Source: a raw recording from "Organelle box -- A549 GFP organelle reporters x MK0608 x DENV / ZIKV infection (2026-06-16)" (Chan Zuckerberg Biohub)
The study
Live A549 human lung adenocarcinoma cells carrying one GFP organelle marker and one mCherry virus reporter are filmed in 3D on a spinning-disk confocal, uninfected or infected with dengue or Zika virus, with MK-0608 (an inhibitor of viral genome replication) or DMSO vehicle.

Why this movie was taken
It is one of 16 fields of well C5 (Zika virus, DMSO), part of a systematic set with this marker that also covers uninfected and drug-treated wells. Fields may overlap and are not independent replicates. Top left: GFP-TOMM20 (mitochondrial outer membrane), maximum projection, perhaps not the cells' whole depth. Top right: label-free phase, one plane. Bottom left: mCherry pAL17, a Zika translocation sensor; from general knowledge, such sensors are anchored in the endoplasmic reticulum and enter the nucleus once cut by viral protease. Bottom right: merge, GFP green, mCherry magenta. Four frames, at 0, 6, 12 and 18 h after the first; filming began a few hours after virus addition, dose not given. 0.353 µm per pixel; gamma 0.7, fixed contrast, brightest parts may saturate. No bleaching, drift or focus correction. Cells can move, divide or detach unseen between frames.

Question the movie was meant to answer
Do the mitochondria, the sensor's distribution or the cells' appearance change over 18 h in this infected, vehicle-treated well, and if so in which cells and when?

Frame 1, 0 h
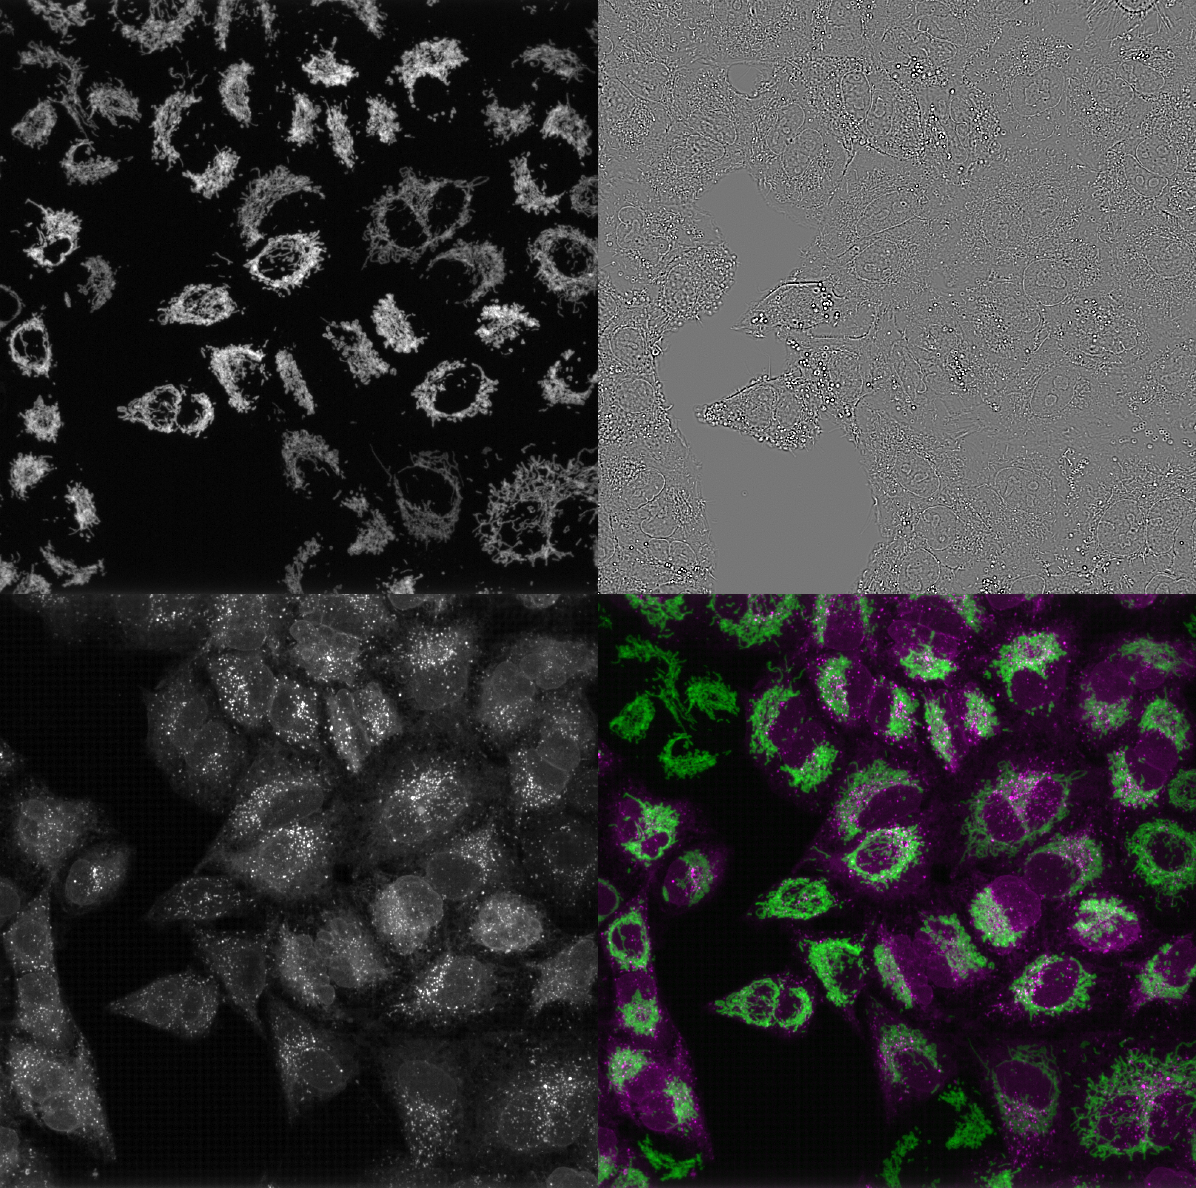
These A549 lung carcinoma cells carry two reporters of infection. TOMM20 marks the mitochondrial outer membrane, so it shows how the network is shaped and placed. pAL17 reports on the virus: Zika translates its genome at the endoplasmic reticulum as one polyprotein, which is cut partly by the viral NS2B-3 protease, and the same protease should free the tethered sensor to enter the nucleus. With only DMSO present, replication is unblocked, and the movie asks which cells show the switch, and whether their mitochondria or health change with it.

Now, a few hours after virus addition, the cells look healthy: nearly all are spread and attached around a cell-free gap. One at the upper edge has a round outline with retraction fibres, probably in mitosis, and none is clearly dying. Mitochondria form dense, threadlike networks that ring the nucleus or cap one side, more open in the largest, flattest cells. The sensor makes an ER haze that outlines the nuclear envelope, with bright puncta beside the nucleus, perhaps lysosomes holding degradation-resistant mCherry. Nuclei carry faint to moderate signal, but uninfected cells of the same set show this too, so it is mostly baseline. Several nuclei are already lobed or folded, so that shape alone does not mark late infection. A few cells, such as the upper-left cluster, have mitochondria but almost no sensor, so they cannot report infection.

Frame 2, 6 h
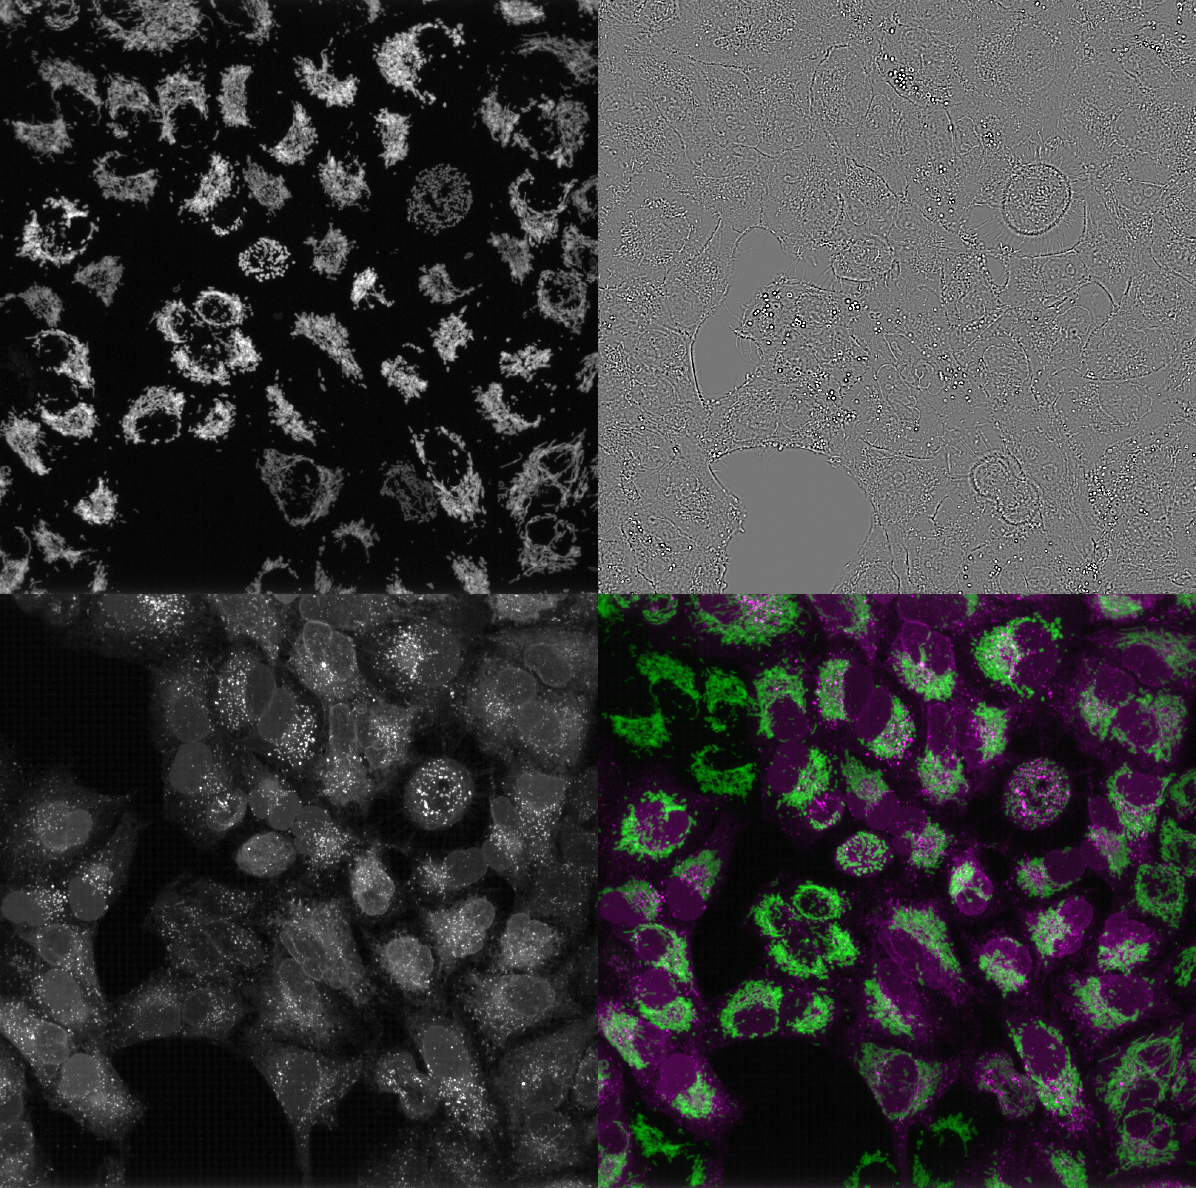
Sensor cleavage is probably beginning. Smooth, filled nuclei now stand out from dimmer cytoplasm at the left edge, along the upper gap and in scattered cells further in: about a dozen nuclei, against about three at 0 h. Uninfected fields of the same set show only none to four at any readable time, so leak alone is unlikely and Zika protease is the better explanation. The switch is still weak: these nuclei are only modestly brighter than before, and many central cells keep ER and nuclear-envelope signal. Puncta persist beside many nuclei.

Mitochondria look shorter in some cells, as rods and grains, but the overall shift is small and large flat cells keep filaments. Infection could drive this fission, but so could imaging or culture stress.

Two rounded cells, with mitochondria scattered as separate fragments, are probably in mitosis, when mitochondria normally divide so both daughters inherit them. A two-lobed cell lower right may be finishing division. None shows obvious blebbing, so death is less likely. Meanwhile spreading cells have bridged the gap, splitting it in two and roughly halving the bare area: the population remains motile and adherent.

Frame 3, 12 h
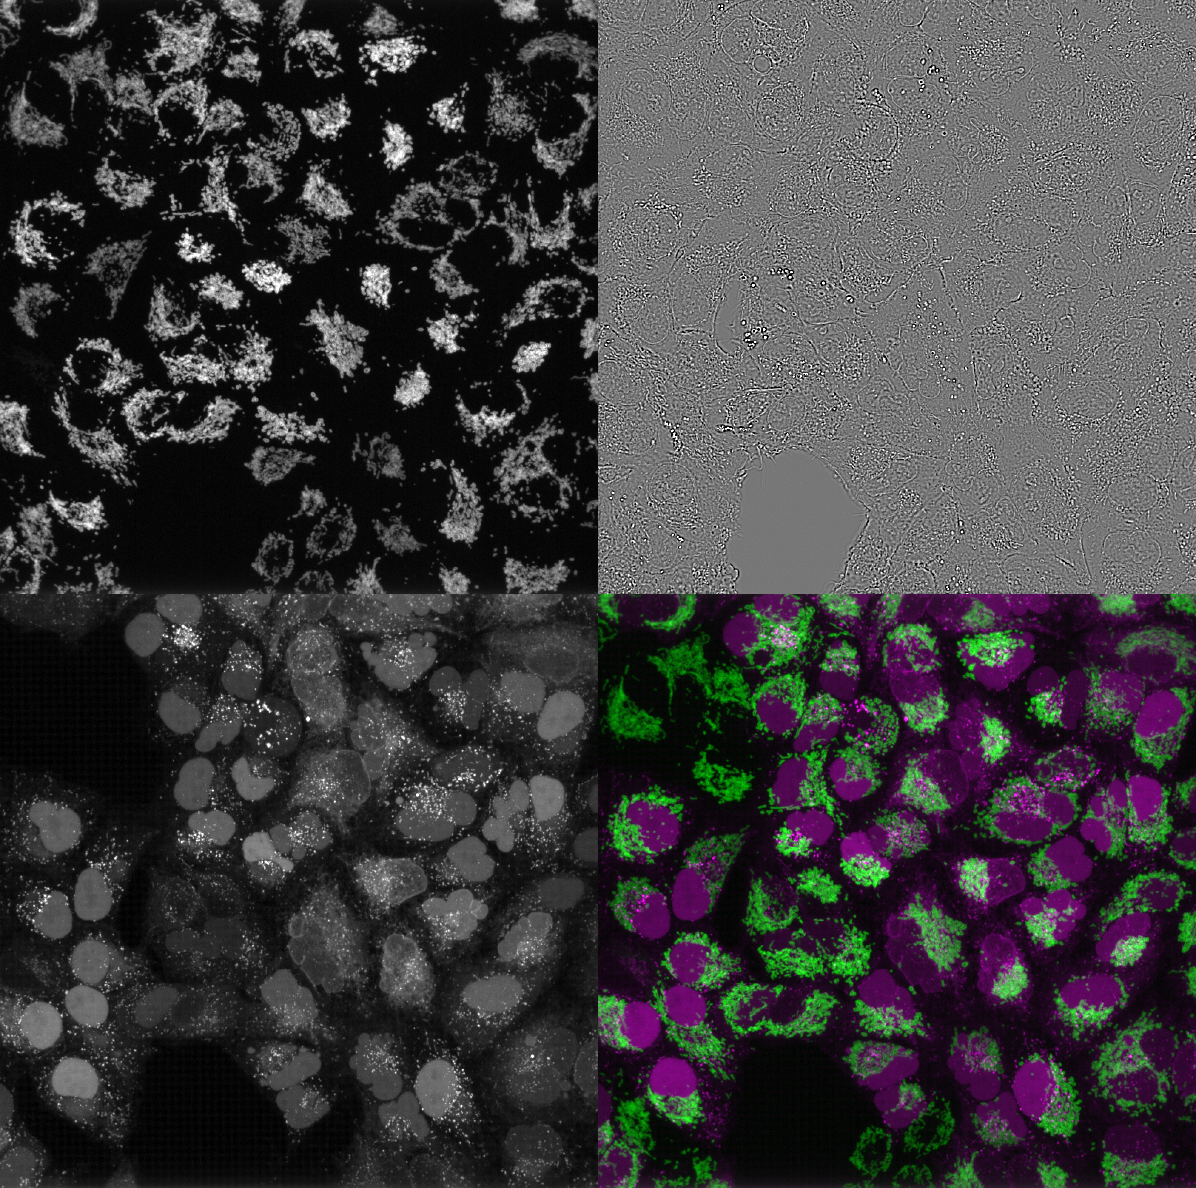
Sensor cleavage is now widespread: nearly fifty nuclei or nuclear lobes are smooth and bright against a dimmed cytoplasm, most strikingly along the left edge and at upper and lower right. Opposite changes in the two compartments suggest the sensor is moving from ER to nucleus, as accumulating Zika protease would cause; uninfected fields show almost none of this at the same time, and infected fields given MK-0608 only about five. Timing varies: several central cells still show ER and nuclear-envelope signal without a filled nucleus, so they are probably uninfected or earlier in infection. Many filled nuclei are indented. In other work Zika replication vesicles cluster on one side of the nucleus, in A549 cells too (PMC13288479), and could press on it, but folded nuclei were present at 0 h and occur in unswitched cells, so crowding or this tumour line's own nuclear shape may contribute.

Mitochondria are now often short, thick grains, compacted beside the nucleus. A large unswitched central cell has them too, so fragmentation does not track the sensor tightly.

Flat, attached cells now occupy both sites of earlier rounding, supporting mitosis over death. A new round cell near the upper gap spreads a weak sensor signal through its whole body with no nuclear outline, beside separate mitochondrial grains; it is probably in mitosis, with its nuclear envelope open. Spreading cells have nearly closed the upper gap and narrowed the lower, with no clear cell loss.

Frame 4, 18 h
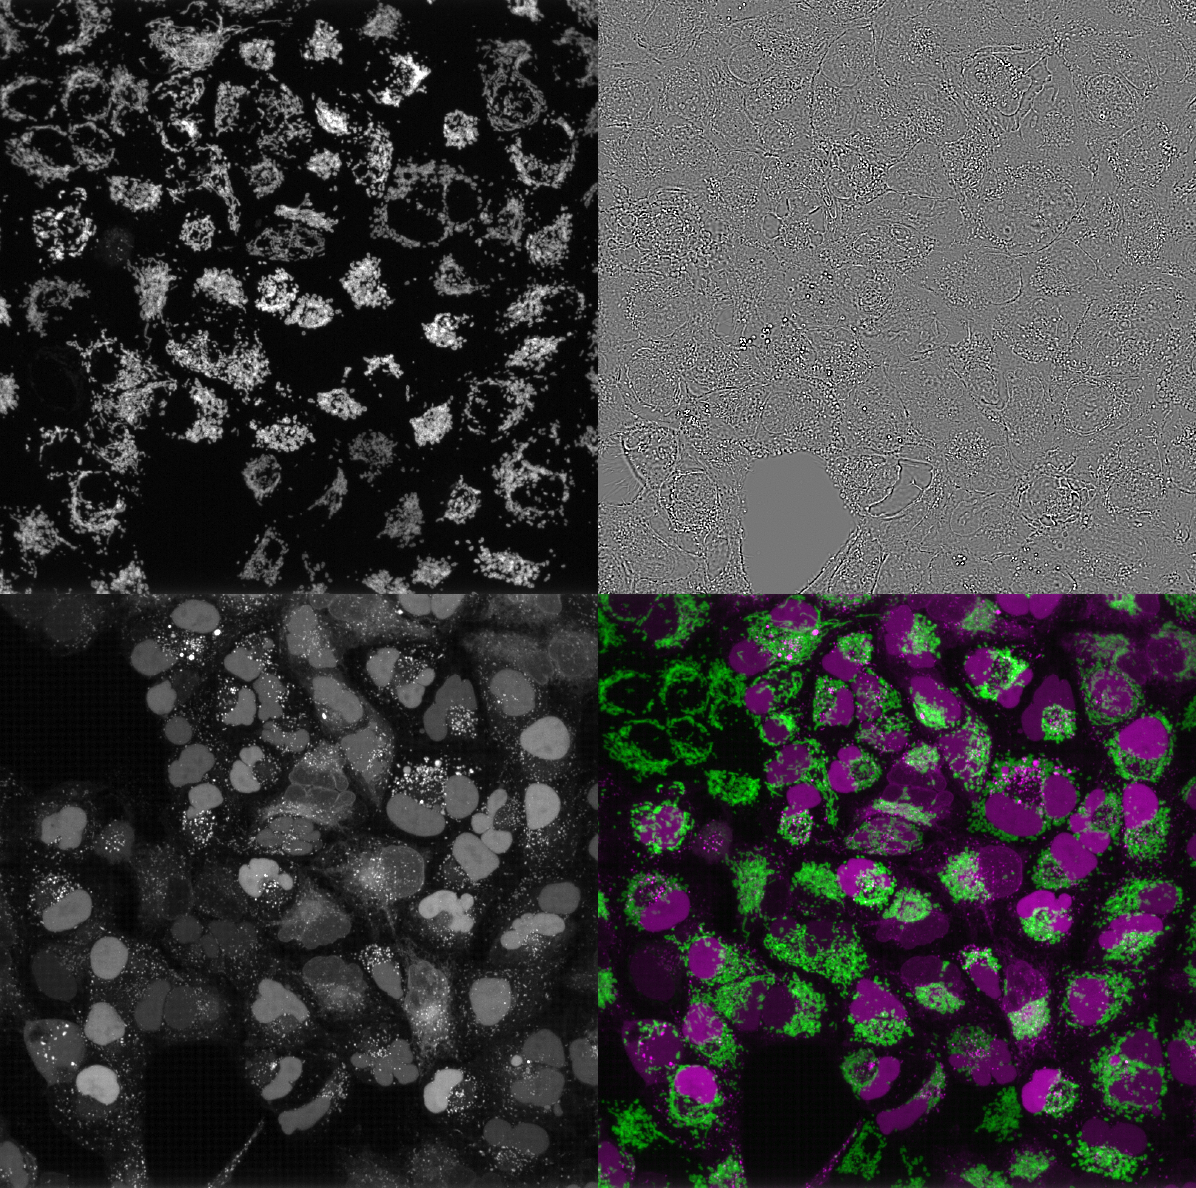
Most sensor-bearing cells now look switched: pAL17 fills brighter nuclei over a dim cytoplasm, and many are deeply indented, crescent-shaped or lobed. In several cells near the centre and lower right, clumped mitochondria sit in the nuclear hollow. A growing ER-derived replication compartment could press on the nucleus and gather mitochondria around it, but neither reporter marks that compartment.

TOMM20 shows many mitochondria as thicker round grains, some ring-like, suggesting swelling as well as fission. The match with the sensor is loose from cell to cell. Just above centre, two neighbouring cells keep pAL17 in the ER and nuclear envelope, yet their mitochondria are compact clumps of grains and short rods; the threadlike network beside them belongs to a neighbour whose lobed nucleus is filled. Across the population the link is better supported, because uninfected cells of the set keep long threads at this time. The sensor-poor upper-left cells also keep threads, though their infection is unknown.

A left-edge cell has scattered thick fragments yet a filled, lobed nucleus, so metaphase is unlikely; its outline is granular, and a small round body beside it has only faint, diffuse TOMM20, so one or both may be dying. At lower left, a cell with retraction fibres has sensor through its whole body and no distinct nucleus, from mitosis or from a failing nuclear envelope. Cells have closed the upper gap and narrowed the lower by about a fifth; death is not widespread.

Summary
Zika makes its proteins at the ER as one polyprotein, cut partly by NS2B-3 protease. That protease should also free ER-tethered pAL17 to enter the nucleus, so the sensor probably reports viral protein production, while TOMM20 shows mitochondrial shape. At 0 h nearly all cells were spread, with mostly threadlike mitochondria, and pAL17 lay in the ER and nuclear envelope with a faint nuclear baseline like that of uninfected cells. By 6 h about a dozen nuclei were weakly filled, and at least two cells had rounded up, probably for mitosis. By 12 h nearly fifty nuclei or nuclear lobes were bright over a dimmed cytoplasm, fitting movement of the sensor from ER to nucleus as protease accumulates, and one more cell was round and probably mitotic. By 18 h the nuclei were brighter still; many were indented or lobed, with clumped and sometimes ring-like, apparently swollen mitochondria in the hollow. Timing differed between neighbours. Cells kept spreading, closing the upper gap by 18 h and narrowing the lower; one or two may be dying at 18 h, but death is not widespread.

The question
The sensor's redistribution is clear: weak at 6 h, widespread at 12 h and strongest at 18 h, although several central cells still show ER and nuclear-envelope signal. The comparison fields support a viral cause. A count of smooth nuclei standing out from their cytoplasm rose here from about 3 to 12, 47 and 57, and similarly in a second field of this well; two uninfected fields never passed four. Two infected fields given MK-0608 stayed near baseline until 12 h (about five) and reached about 19 to 29 at 18 h, so blocking replication delayed the switch without abolishing it. These are few wells, and one uninfected field has no usable 6 h frame.

Mitochondria change less sharply, with modest shortening at 6 h and more obvious grains at 12 and 18 h. Uninfected cells largely keep threads at 18 h, and in other cell types Zika gives short rods and swollen puncta by 24 h (PMC7785723), so infection probably contributes. But some unswitched cells have grains and at least one switched cell keeps threads, so the link is loose in single cells. Indented nuclei become prominent at 12 and 18 h, although some were lobed at 0 h; overall attachment changes little. Sensor-poor cells cannot be scored, and six-hour gaps prevent exact switch times or secure tracking.

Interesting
First, nuclei become crescent-shaped, with mitochondria in the hollow, mostly in switched cells. Zika replication vesicles cluster on one side of the nucleus in A549 cells (PMC13288479), so such a compartment could push on the nucleus and draw mitochondria in. Confidence is moderate for the association, low for the cause, since folded nuclei also occur in unswitched cells; staining viral double-stranded RNA, ER and lamin in the same cells would test it.

Second, a large upper-right cell with two mitochondria-free nuclear areas at 0 h may be the one rounded at 6 h; a large flat cell there has two filled nuclei at 12 and 18 h. This could be mitosis without cytokinesis, but identity is uncertain, and it may have been binucleate already. Imaging every ten minutes with a DNA marker, infected and uninfected, would tell.

Third, sensor puncta gather into coarser clusters beside some filled nuclei by 18 h. Lysosomes or autophagic bodies may be enlarging with undegraded mCherry, or the sensor may be aggregating; Zika induces aggresomes in A549 cells (PMC13288479). Uninfected cells also gather coarse puncta by 18 h, so this may owe nothing to infection. Confidence is low; LAMP1 or LC3 labelling and lysosomal inhibition would distinguish these.

